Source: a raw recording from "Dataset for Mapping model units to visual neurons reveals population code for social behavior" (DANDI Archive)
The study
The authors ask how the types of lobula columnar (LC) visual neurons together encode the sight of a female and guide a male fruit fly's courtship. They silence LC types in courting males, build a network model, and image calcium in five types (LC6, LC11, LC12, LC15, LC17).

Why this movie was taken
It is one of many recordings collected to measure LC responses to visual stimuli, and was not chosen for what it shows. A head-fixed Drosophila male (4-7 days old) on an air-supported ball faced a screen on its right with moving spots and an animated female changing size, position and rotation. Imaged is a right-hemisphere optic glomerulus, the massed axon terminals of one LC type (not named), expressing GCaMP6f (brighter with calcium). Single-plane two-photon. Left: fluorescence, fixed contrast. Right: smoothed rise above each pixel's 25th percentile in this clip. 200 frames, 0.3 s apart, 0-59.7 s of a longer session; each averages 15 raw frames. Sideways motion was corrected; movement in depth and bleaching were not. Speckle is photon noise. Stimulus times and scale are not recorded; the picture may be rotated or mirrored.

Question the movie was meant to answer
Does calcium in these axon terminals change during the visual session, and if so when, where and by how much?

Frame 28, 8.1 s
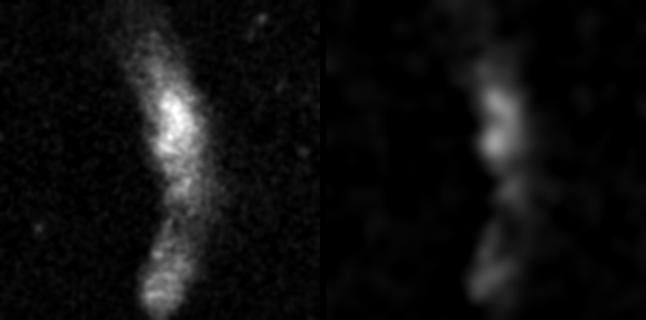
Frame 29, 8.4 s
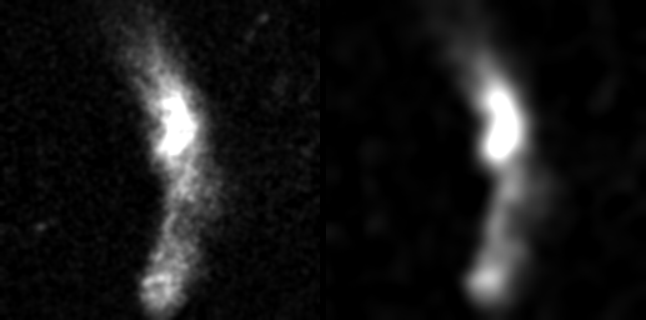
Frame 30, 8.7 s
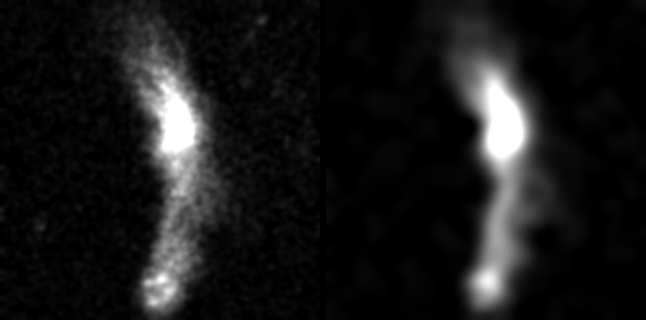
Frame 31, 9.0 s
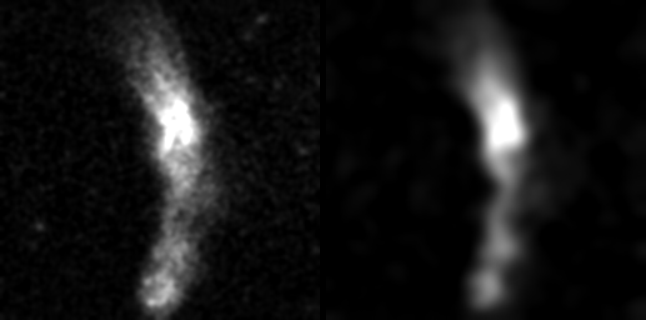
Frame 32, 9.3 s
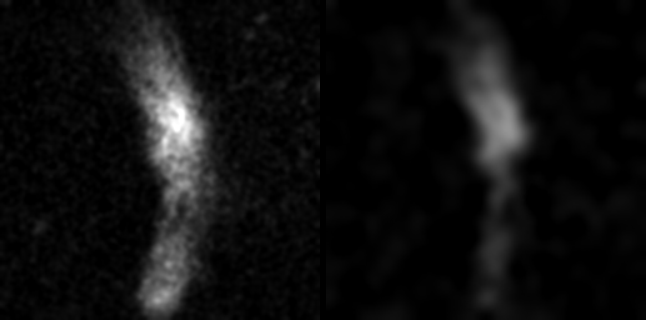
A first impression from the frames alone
The strong response starts together everywhere but ends about one sample later in the upper terminals. Seen: all parts gain a similar 17-24% at 8.1 s, so onset looks synchronous. Using the note values, successive 0.3 s losses after 8.7 s are roughly 40% then 70% in the waist, but only about 17%, 28% and 61% in the tapering end. The core loses about 40% by 9.3 s and two thirds by 9.6 s. Inference: once the upper parts fall, they fall almost as fast as the waist did, so drive that ended about 0.3 s later there fits better than uniformly slower pumps or buffers. Possible causes are different LC cells contributing to different parts as an object crosses the view, or regional presynaptic inhibition ending release sooner in the waist and lobe. A small depth shift may exaggerate the loss in the lobe.

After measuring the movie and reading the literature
Uneven fading of one calcium flash, probably movement
In one fly, a bundle of visual nerve endings lit up everywhere at once but appeared to dim about a quarter of a second later at one end, and a brightness tilt seen twice elsewhere in the same film without any response, probably brain movement, can account for most of that difference.

The tests that would settle the cause cannot be run here: raw 50 Hz frames, repeats of one stimulus, a structural channel. What follows rests on one strong response in one fly.

Optic glomeruli collect the axon terminals of one type of lobula columnar neuron and are usually read as one summed signal. The first reader saw the response near 8.7 s begin everywhere together but end later in the upper terminals. That is in the pixels. Without clipped pixels, half-rise agrees within 0.01 s (noise 0.07 s), while half-decay is 0.26 s later in the upper part and 0.15 s later in the core than below. At 9.3 s the upper end keeps 55% of its peak, waist and lobe 16-23%. Against the movie's own fluctuations p is about 0.02.

The inference is weaker. A later end of drive and a slower decay fit equally well (chi2 31.9 and 32.3). And the glomerulus shows a seesaw, upper brighter while lower dimmer, that reaches the same size in two response-free episodes, near 6 and 46 s, the second with displacement of the lower lobe. One shared time course plus this seesaw explains the decay frames to within noise. Fine texture taken from either episode is recovered in the other and is weakly present at 9.3 s in both parts of the tissue (8 of 8 fits positive, high-pass values about 0.8-2 sd each). I infer tilt or depth movement as likeliest, about 60%. Rigid registration would leave it; frame averaging alone could not make it.

Evidence against: a simulated real lag is absorbed by the seesaw just as well; texture at 9.0 s is mixed; at 9.6 s the upper part keeps more response than the lower even after the fits (0.35 and 0.30 against 0.07 and 0.06); the seesaw must rise just in the decay. A real later end (20%) or slower decay (15%) remain open, and their mechanisms are untested.

No gradient followed the largest transient in 0 of 5 other movies, that is, none showed it, but only one was sensitive, and that one departs from a single waveform in another way. A secondary transient in another movie fell unevenly and was not tested against noise.

The source paper sums over the glomerulus and reports no timing within it in the passages read. Depth shifts that change synaptic GCaMP brightness are known; coarse axon topography is a possible substrate if the lag is real. The label 'artefact' is my best reading, not a proof.

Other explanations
A. Real regional difference in when activity ends (different LC cells, or regional inhibition): about 20%. For: synchronous rise, graded decay, p about 0.02, upper residue at frame 33. Against: 1 event; absorbed by the seesaw term; no gradient in the one sensitive other movie. Which cells, and inhibition, are untested.
B. Real slower calcium or indicator decay in the upper end with common end of drive: about 15%. Separate decay constants (0.42, 0.35, 0.27, 0.26 s; chi2 32.3) fit as well as separate offsets (2.02, 1.85, 1.77, 1.77 s; chi2 31.9); fully common 41.5. The first reader's preference for offset over slower decay is not supported.
C. Display clipping: about 2%. Unclipped bands (y 0-75, 185-275) show it alone.
D. Photon noise or indicator saturation: about 3%. The tapering end is dim with dF/F about 0.5; the band with the largest dF/F (0.9) decays quickly.
E. Processing: averaging 15 raw frames treats all regions alike and cannot make a 0.26 s regional lag, but it hides fast decay and movement within 0.3 s. Rigid registration leaves tilt, shear and depth, which could make it (this is the main explanation). Mirrored edges can touch only the first bands; y 40-75 shows the effect too. The right panel's 25th-percentile baseline was not used for timing. The one-minute excerpt limits the count to one event.

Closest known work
Nearest for the explanation: PMC7318612 (opened): depth shifts change synaptic GCaMP brightness in single-plane imaging and alter conclusions. Same artefact class; mouse cortex, with a red marker. Nothing new is left if movement is the cause.
Nearest for the biology: PMC7744102 (opened): LC6 axons keep coarse retinotopy along the glomerulus and receive feedback from putatively inhibitory LC6G1. Same: a substrate for regional timing; differs: no timing inside LC terminals in the passages read. Left as new only if the lag is real: later switch-off at one end.
PMC9849133 (opened): rough axon topography in LC4, LC9, LC22, LPLC1, LPLC4, traces in LC16; anatomical.
PMC5293491 (opened): looming evokes responses in axons spanning LC6 and LC16 glomeruli, integrated over each; no regional decay in the passages read.
PMC9651947 (opened): whole-glomerulus responses with a red structural marker as motion control.
PMC8270923 (not opened; abstract): axon differences within frog olfactory glomeruli; a lead only.

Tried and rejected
Fourier registration with a normalisation option failed; replaced by plain cross-correlation. Clipping rejected. Offset versus decay-constant fits did not discriminate. Profile regression cannot separate motion from lag. The first texture test was mixed; it was repeated with independent episodes as template and positive control, which leans to movement but is not decisive. Specks are too faint to track reliably (shift sd 1.5 px).

